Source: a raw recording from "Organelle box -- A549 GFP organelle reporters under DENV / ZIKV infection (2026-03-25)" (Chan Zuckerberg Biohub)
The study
Live A549 human lung adenocarcinoma cells, each well carrying one GFP-tagged organelle marker (NPM1, H2BC21, ACTB, SLC3A2 or G3BP1), were imaged in 3D every 6 hours on a spinning-disk confocal. There were two uninfected wells, one with Dengue virus and one with Zika virus per marker.

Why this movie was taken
It is one uninfected control field (well A5) of the G3BP1 set, for comparison with the infected wells. Left: GFP-tagged G3BP1, listed as a stress granule marker, as a maximum projection that may not span the cells' whole depth; gamma 0.7, fixed contrast, and the brightest parts can saturate. Right: label-free phase, one plane, reconstructed from brightfield. Scale 0.353 µm per pixel. Only 4 frames, at 0, 6, 12 and 18 h after the first; in infected wells filming began a few hours after virus was added. No virus or stress treatment is listed for this well. Cells can move, divide or detach unseen between frames, and bleaching, drift and focus are not corrected. The field was not chosen for what it shows and may be uneventful.

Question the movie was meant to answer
Without virus, how is the G3BP1 signal distributed within cells, and do its pattern or brightness, or the cells' number, shape and arrangement, change over 18 h?

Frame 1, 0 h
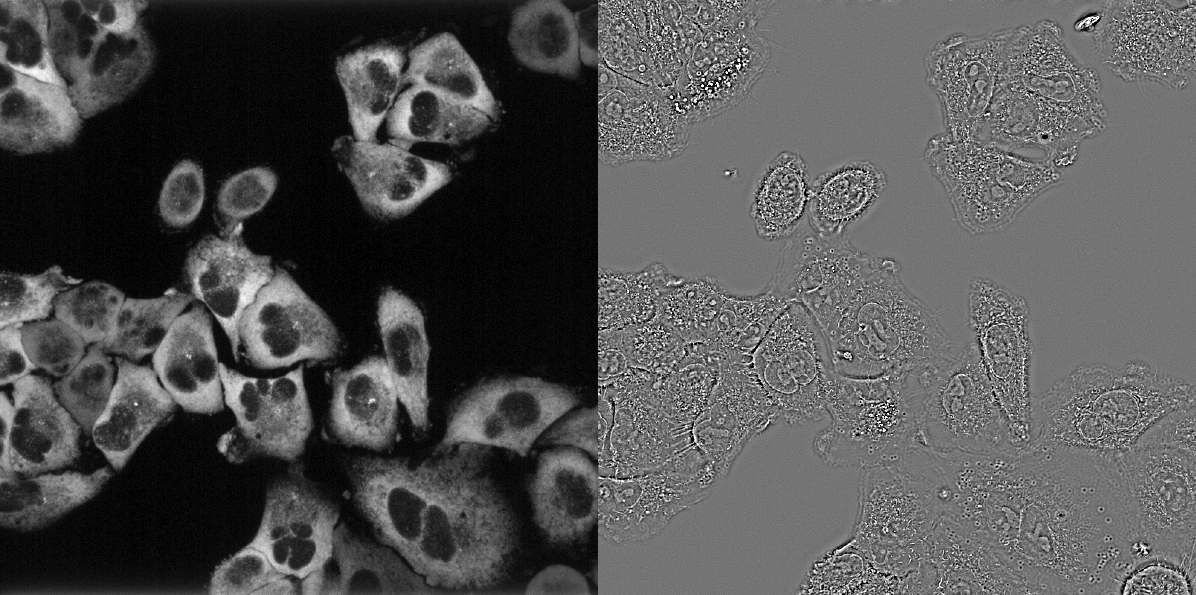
These A549 cells are lung adenocarcinoma epithelial cells carrying GFP-tagged G3BP1, an RNA-binding protein that is known to stay dispersed in the cytoplasm while translation runs normally. When stress stalls translation, mRNA released from ribosomes binds G3BP1 and drives it to condense into stress granules, and flaviviruses such as Dengue and Zika are reported to interfere with that response (PMC6613768). This uninfected well asks what the protein and the cells do without virus.

At the start the cells look unstressed: G3BP1 fills the cytoplasm almost evenly and is largely excluded from nuclei, with none of the many large cytoplasmic granules expected of a full stress response. About two in five cells hold one or a few bright specks, mostly beside or over the nucleus. These could be minor G3BP1 assemblies, material gathered near the centrosome, or autofluorescent vesicles; the marker alone cannot say. G3BP1 level differs between neighbours, probably through uneven expression and cell thickness. Several cells have lobed or multiple nuclei, including a large, thinly spread one with two, which suggests past division errors.

The cells form flat, cohesive islands separated by bare substrate, so they have room to spread and multiply, and division is probably under way. A smooth, refractile cell cut off by the field edge has rounded up with G3BP1 throughout, as in mitosis. Two compact oval cells lie side by side, touching at one narrow point, with nuclei less dark than those of flat cells. They are probably recent daughters, though cytoplasm above the nuclei of such tall cells could also pale them.

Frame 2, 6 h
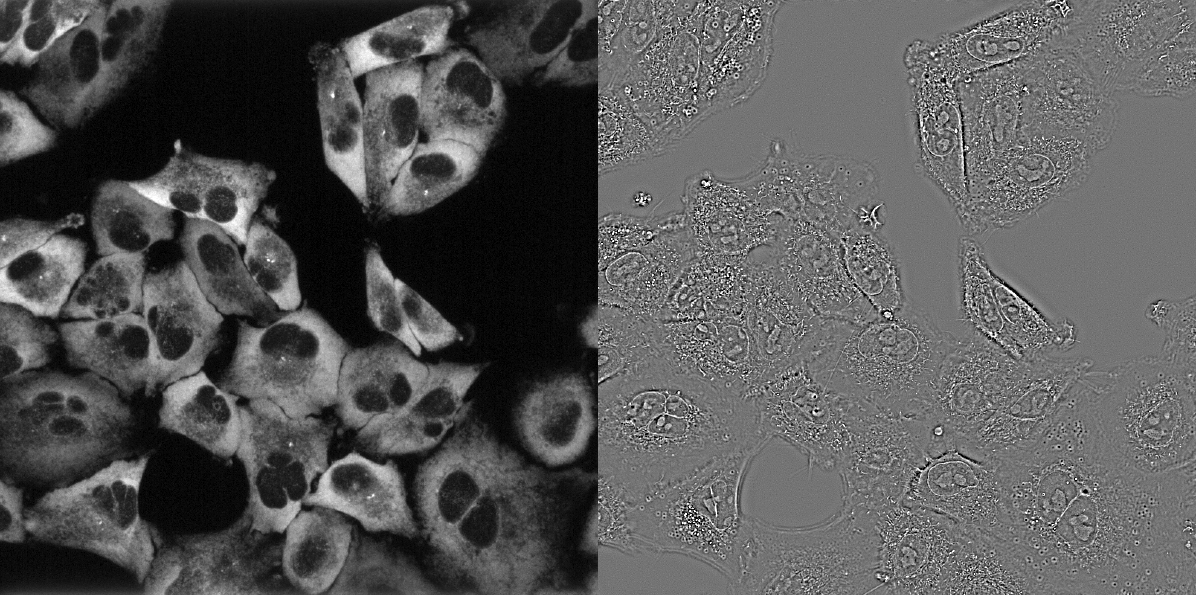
The island cells have spread and rearranged into a more continuous sheet, filling much of the bare substrate between the lower groups. Covered area rises from roughly 60% to over 70% of the field while the cell count stays near forty, so spreading and migration rather than added cells account for most of it. Some bare substrate remains as a rounded gap, enclosed by cells with smooth, concave edges; that shape suggests contractile actin along the margin, though actin is not labelled. The compact oval pair is no longer where it was and has probably flattened into the island edge, as expected of post-mitotic daughters, but 6 h is too long to trace them. Two slender cells now lie where one elongated cell stood, and the upper island has gone from four cells to five; division or migration could explain either.

G3BP1 stays dispersed in the cytoplasm at similar brightness, so this movement occurs without visible stress-granule assembly. Small specks near nuclei are still present, with no sign of spreading through the cytoplasm. The large binucleate cell and a four-lobed neighbour probably persist, judging by their nuclear shapes, which suggests these nuclear abnormalities are compatible with survival.

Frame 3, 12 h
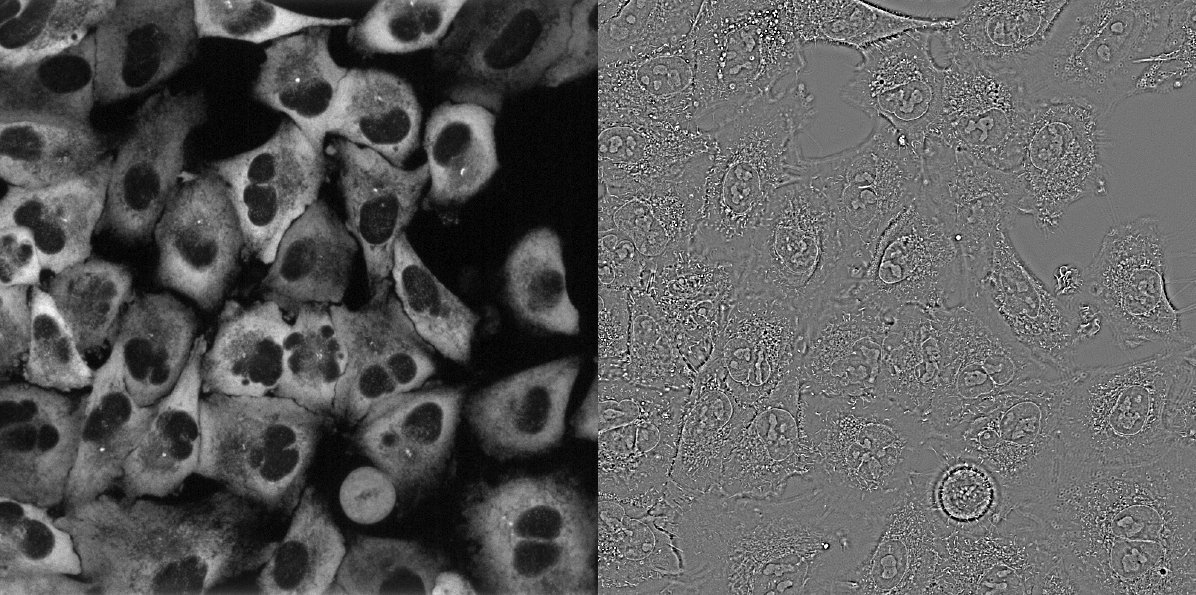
The cells go on spreading without virus, and one low in the sheet has rounded up and is probably in mitosis, the clearest sign of division so far. It forms a tall, sharply refractile ball, and G3BP1 fills it with no normal dark nucleus, as expected once the nuclear envelope breaks down and the cytoplasmic protein mixes into the former nuclear space. A narrow darker streak about 10 µm long crosses its centre and may be the chromosomes, which would exclude the protein, but DNA is unlabelled. A detaching cell could also round up, but this one is smooth, without blebs or fragments.

The upper island has loosened, and its region now joins the lower sheet. The enclosed gap has gone, and the gaps that remain above and beside the sheet are remnants of substrate already bare at 6 h. Most of the other spaces dark for G3BP1 are covered by thin cell margins in phase. Cells now cover about nine tenths of the field, yet there are still only about forty, so spreading and migration continue to do most of the filling. Most cells cannot be matched across 6 h, though a large binucleate cell and a multilobed one are probably those seen before.

G3BP1 remains dispersed at similar brightness, with only a few mainly perinuclear specks per cell, so closing of the sheet and probable mitosis bring no visible stress-granule response. Lobed and fragmented nuclei are still common.

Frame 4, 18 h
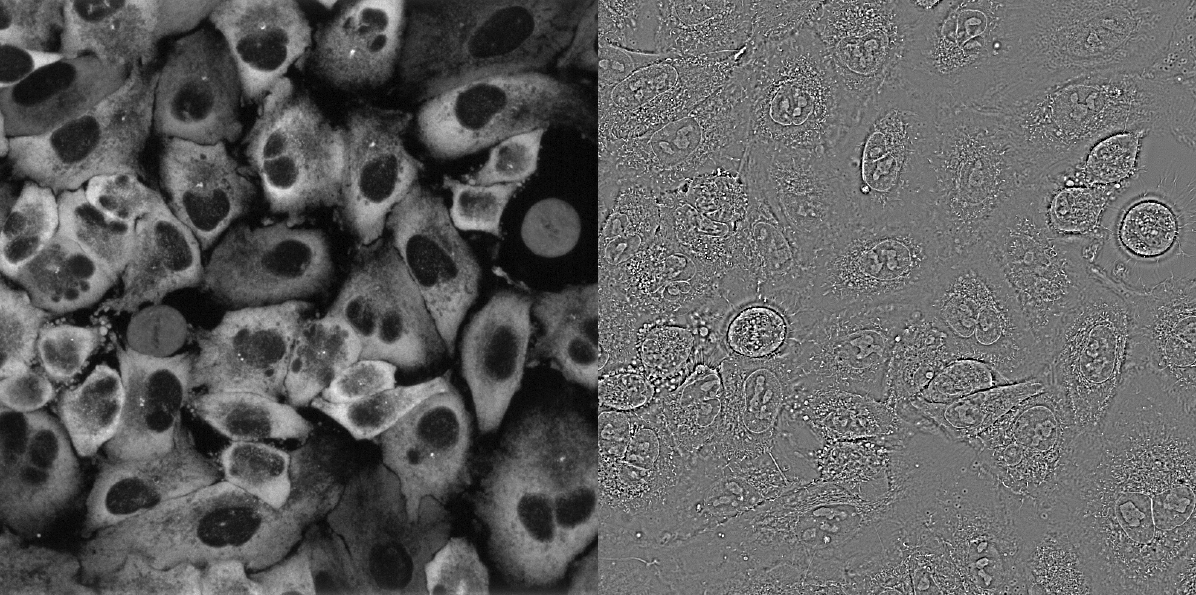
The uninfected cells are still dividing: two are now rounded, one beside a gap and one within the sheet. Both are smooth and refractile, with G3BP1 throughout and no normal dark nucleus, so both are probably in mitosis. The one within the sheet has a single straight darker bar about 15 µm long, as expected of a metaphase plate seen edge-on; the other has an irregular, broken dark patch, perhaps chromosomes not yet aligned or a tilted plate. Chromosomes would exclude the protein, but DNA is unlabelled.

The ball seen at 12 h is gone. Several small, compact cells have appeared, some in adjoining pairs, and are probably recent daughters that have not fully spread, though none can be traced to that mother. Small beads containing G3BP1 lie around several of them, probably blebs or remnants left at the retracting edge; injury could also shed them. The count has risen from about forty to about fifty, so added cells now crowd the sheet, and little bare substrate remains. Many central cells, including a binucleate one, stay recognisable and have mostly shifted with their neighbours.

G3BP1 remains dispersed. Several compact cells have a bright rim of cytoplasm, but they overlap in brightness with flat cells. The two rounded cells, presumably the tallest, are among the dimmer ones, so thickness alone does not set the signal; cell-to-cell expression and how tightly the cytoplasm is packed may contribute. Specks stay few and mostly perinuclear. Across the four time points, spreading, division and crowding brought no visible stress-granule response; brief granules between frames could be missed.

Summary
G3BP1 is known to stay dispersed while translation runs and to condense with stalled mRNA under stress. In these uninfected A549 cells it stayed dispersed through the cytoplasm and largely out of interphase nuclei in all four frames, while the epithelium spread, divided and closed into a sheet.

At 0 h the cells formed separate islands with much bare substrate between them; one cell at the field edge had already rounded up and a compact pair were probably recent daughters. By 6 h they had spread into a more continuous sheet around a smooth-edged gap. By 12 h the upper island had joined the sheet and that gap had gone, leaving remnants of older bare substrate. One cell had rounded up, probably in mitosis, with G3BP1 filling it around a narrow dark streak. At 18 h that ball was gone, two others had rounded, and small compact cells, some paired and probably recent daughters, crowded a nearly filled field. Cover rose from roughly 60% to 90% by 12 h with the count near forty throughout, so spreading and migration did most of the filling; the count then rose to about fifty, probably through division. Lobed and multiple nuclei were common throughout, and most cells carried few or no specks.

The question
The movie answers this partly. Distribution is clear: all four frames show diffuse cytoplasmic G3BP1, with a few mainly perinuclear specks and no widespread granules. Bright specks number about 20 to 35 per frame with no rising trend, although cell number grows; the same count in a Zika-infected field rises from 6 to 130 as granules appear, so such a change would have been noticed. The exceptions to nuclear exclusion are the rounded cells, where the signal fills the whole cell apart from a central darker bar or patch in the three fully in view.

Average brightness within the cells changes by only about 5% over 18 h, without bleaching or focus correction, so no real change is shown. Individual cells differ far more, and thickness alone does not explain this, because the two rounded cells at 18 h are relatively dim. Cell number and coverage clearly rise between 0 and 18 h, and the islands merge. Division rates, cell fates and brief granules cannot be judged at 6 h intervals, cells may enter from outside the field, and one field cannot represent all uninfected cells.

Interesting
1. Lobed, multiple or fragmented nuclei are common from 0 h, so filming did not start them. Failed cytokinesis or missegregation could be responsible; the abnormality is clear, its cause is not. DNA-labelled time-lapse every few minutes, beside untagged parental A549 cells, would show how they arise and whether the tagged line is unusual.

2. About two in five cells carry one or a few bright specks, mostly near the nucleus. They could be small G3BP1 assemblies, centrosomal material or autofluorescent vesicles; I cannot favour one. Untagged cells would test autofluorescence, pericentrin staining the centrosome, and poly(A) RNA or TIA1 staining with cycloheximide a stress-granule identity.

3. Rounded cells keep G3BP1 diffuse, with a central darker streak, bar or broken patch at 12 and 18 h. Mitosis is likely, and chromosomes are the probable cause of the dark zone. Other work reports that translation is repressed and stress granules disassemble in mitosis, while different small RNA-protein bodies, which may contain G3BP, form (PMC8626422); none is evident here, though they may be too small to see. A DNA dye would test the dark zone, and arsenite given to mitotic and interphase cells would test whether mitosis blocks condensation here.

